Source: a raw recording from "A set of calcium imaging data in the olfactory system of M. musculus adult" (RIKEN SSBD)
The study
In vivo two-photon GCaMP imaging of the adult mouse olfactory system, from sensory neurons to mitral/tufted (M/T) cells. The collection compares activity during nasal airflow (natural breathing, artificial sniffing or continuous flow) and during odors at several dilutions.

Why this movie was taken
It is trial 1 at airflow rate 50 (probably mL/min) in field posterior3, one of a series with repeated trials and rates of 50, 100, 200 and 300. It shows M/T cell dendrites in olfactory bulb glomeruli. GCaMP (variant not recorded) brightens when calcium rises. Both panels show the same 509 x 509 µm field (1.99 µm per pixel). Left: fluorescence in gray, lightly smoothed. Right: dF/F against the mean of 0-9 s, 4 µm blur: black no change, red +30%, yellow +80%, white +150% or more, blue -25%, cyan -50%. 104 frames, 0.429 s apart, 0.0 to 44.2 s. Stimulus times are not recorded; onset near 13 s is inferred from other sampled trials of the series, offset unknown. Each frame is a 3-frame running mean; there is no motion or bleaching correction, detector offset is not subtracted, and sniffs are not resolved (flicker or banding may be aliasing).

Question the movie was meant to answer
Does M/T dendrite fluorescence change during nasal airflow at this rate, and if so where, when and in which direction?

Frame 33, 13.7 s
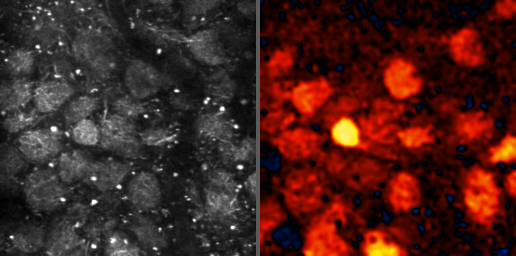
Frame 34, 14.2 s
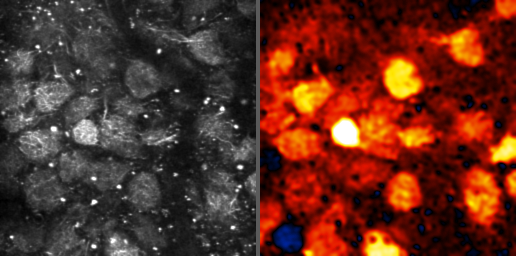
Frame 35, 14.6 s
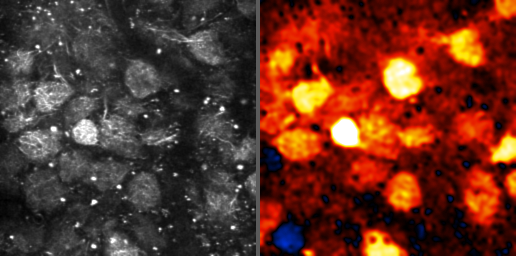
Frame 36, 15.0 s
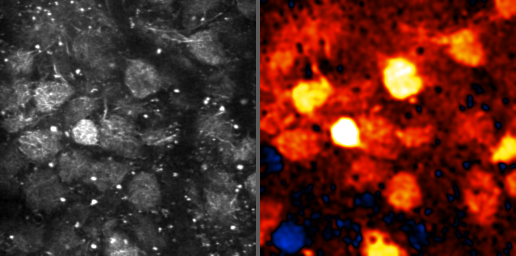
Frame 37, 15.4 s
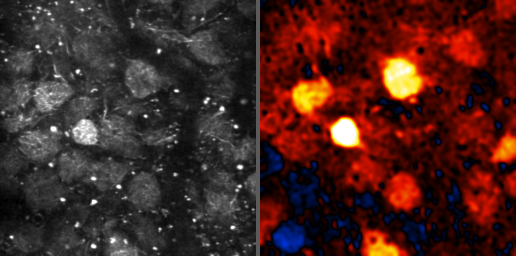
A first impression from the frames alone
A non-adapting suppression in a glomerulus that was fluctuating before airflow. Frames: this glomerulus falls from 13.7 s, settles near -15 to -17% and stays almost flat until about 24.5 s, while neighbouring excitation rises and decays several-fold. Before airflow it swung both ways (high near 2.1 and 7.3 s, low near 3.4, 5.6 and 9.9 s). The notes report the same suppression in five other trials. Inference: a flat floor that ignores the decay of the surrounding excitation fits withdrawal of a fluctuating tonic or breath-linked input better than lateral inhibition scaled to its active neighbours. Steady inhibition from slowly adapting interneurons remains possible. Detector offset is not subtracted, so the true fractional fall is probably larger.

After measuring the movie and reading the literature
Nasal airflow quiets one restless smell glomerulus
One relay station for smell that was flickering on its own in a mouse brain went dim and steady for about ten seconds while air was apparently blown through the nose, in all six recordings checked, but why it did so cannot be told from these movies.

The cause is untested: there is no recording of sensory terminals, no drug, no breathing trace and no no-flow trial. What can be said is that the observation holds for one glomerulus in 6 of 6 movies of one field.

At the lower left, a glomerulus that was restless before airflow dims as its neighbours light up and stays dim for about ten seconds. In the main movie it lies near -17% in the dF/F panel, as the reader said; across movies the floor is -16.7 to -25.1%. The dip fills all four quadrants evenly, dark septa do not dim, and the signal returns to or above baseline. Motion, bleaching and display do not explain it.

Its flicker is also lost. Before flow it is among the most variable places in the field; during the dip it is among the quietest, while the field median does not fall. Frame averaging is identical before and during flow, so it did not create this, though it would hide faster activity. Of 13 hand-placed regions only this one is suppressed without first being excited. The simplest inference is near-silencing of ongoing mitral/tufted activity.

The reader argued that a flat floor, indifferent to decaying excitation, favours a withdrawn input. The indifference is real: the excitation index falls from 0.38 to below 0.01 while the floor hardly moves. But silenced cells cannot report further inhibition, so strong lateral inhibition would look the same. Across six trials the dip is deeper where flow and sustained excitation elsewhere are greater, which are confounded. Even this is weak: three trials at one rate differ, and the floor normalised to stable pixels shows no significant trend. Slow recovery fits either a slowly rebuilt odour-driven input or slowly released inhibition. The breath-linked version is least supported, because visible fluctuations were slow and not shared with other glomeruli, but breathing is unresolved.

The nearest paper opened reports that clean-air inhalation briefly suppresses some tufted and mitral cells and some sensory inputs, and proposes flushing of odours from the animal's own nose (PMC6597857). Glutamate imaging favours lost input in suppressive responses but leaves room for inhibition (PMC8059884). Left as new is the ten-second, quiet floor of a whole glomerulus in apparently steady air. The probable source paper (Iwata et al. 2017) could not be opened and its Figure 1E may show this.

The deciding test is imaging this glomerulus's sensory terminals during flow, with and without GABA receptor block, and with filtered versus odorised air.

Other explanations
1. Withdrawal of tonic sensory drive not tied to breaths, e.g. clean air flushing nasal or ambient odour (about 35%). For: lost fluctuation, flat floor, slow recovery, and clean-air suppression seen even in some OSN inputs (PMC6597857). Against: no sensory-terminal data; grading with flow not secure.

2. Withdrawal of breath-linked input, the reader's other wording (about 10%). For: not excluded, since breathing was not recorded and is averaged and aliased. Against: pre-flow peak frequencies 0.08-0.40 Hz and mean correlations with 12 other ROIs of +0.01 to -0.37, unlike a shared drive (the negative values may partly come from normalisation or ROI choice).

3. Inter-glomerular inhibition, slow or saturating (about 45%). For: fall close to the onset of excitation, cross-trial ranking with sustained excitation, slow recovery and signal above baseline afterwards. Against: no tracking of the several-fold decay within a trial unless already silent; glutamate imaging favours lost input for suppressive responses (PMC8059884).

4. Direct inhibition of sensory neurons by flow, or loss of central drive (about 8%): untested.

5. Artefact of motion, focus, shadow, bleaching or display (about 2%): opposed by; a small focus change cannot be fully excluded but would not selectively quiet one glomerulus.

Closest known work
PMC6597857 (passages opened) is nearest: inhaled clean air alone suppresses ongoing calcium in 21/231 superficial tufted and 2/89 mitral cells and some OSN inputs; flushing of intranasal odour is proposed; suppression by odour shows only when ongoing activity is high. Same: air-only suppression of active cells. Differs, and left as new: a ten-second flat floor with lost fluctuation in a whole glomerulus under apparently continuous flow.

PMC8059884 (passages opened): M/T calcium suppression usually accompanied by glutamate suppression; the authors favour lost input but allow inter-glomerular inhibition; in anaesthetised mice calcium suppression was more frequent than glutamate suppression. Differs: mainly odours.

PMC11908152 (passages opened): odour-suppressed M/T glomeruli deepen with concentration and suppression correlates with excitation elsewhere. Differs: odour, awake mice.

PMC13116878 (passages opened): glomerulus-specific, fluctuating basal activity, lowered by nostril plug. Differs: no flow-evoked dip.

PMC3027679 (passages opened): M/T units and nasal flow rates in rats, breathing uncoupled. Differs: electrophysiology.

PMC7335155 (passages opened): odour antagonism in OSNs. Differs: not airflow.

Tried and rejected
Rejected as causes: in-plane drift, bleaching, general dimming, ROI choice, clipping. Proportional dimming as the cause of lost variance: brightness falls 17-25% (dF/F panel) while SD falls about 85-90%. Frame averaging: the 3-frame mean is the same before and during flow, so it cannot create the loss, though it hides fast activity. Display excerpting: all 104 frames used.

Against or weakening my reading: depth differs between trials at the same rate; the normalised floor shows no significant trend with rate, so my earlier flow-graded wording is narrowed; depth does not rank with peak excitation; within-trial correlation with summed excitation changes sign, +0.61 to -0.30; variability predicts suppression only weakly over grid points, rho -0.01 to -0.33, non-independent. Three other ROIs also go quiet, in 3-4 of 6 movies, and two of them below -10% in 4-5 of 6, but after being excited.

One reader detail is loose: recovery starts at about 24.0 s, not 24.5 s.

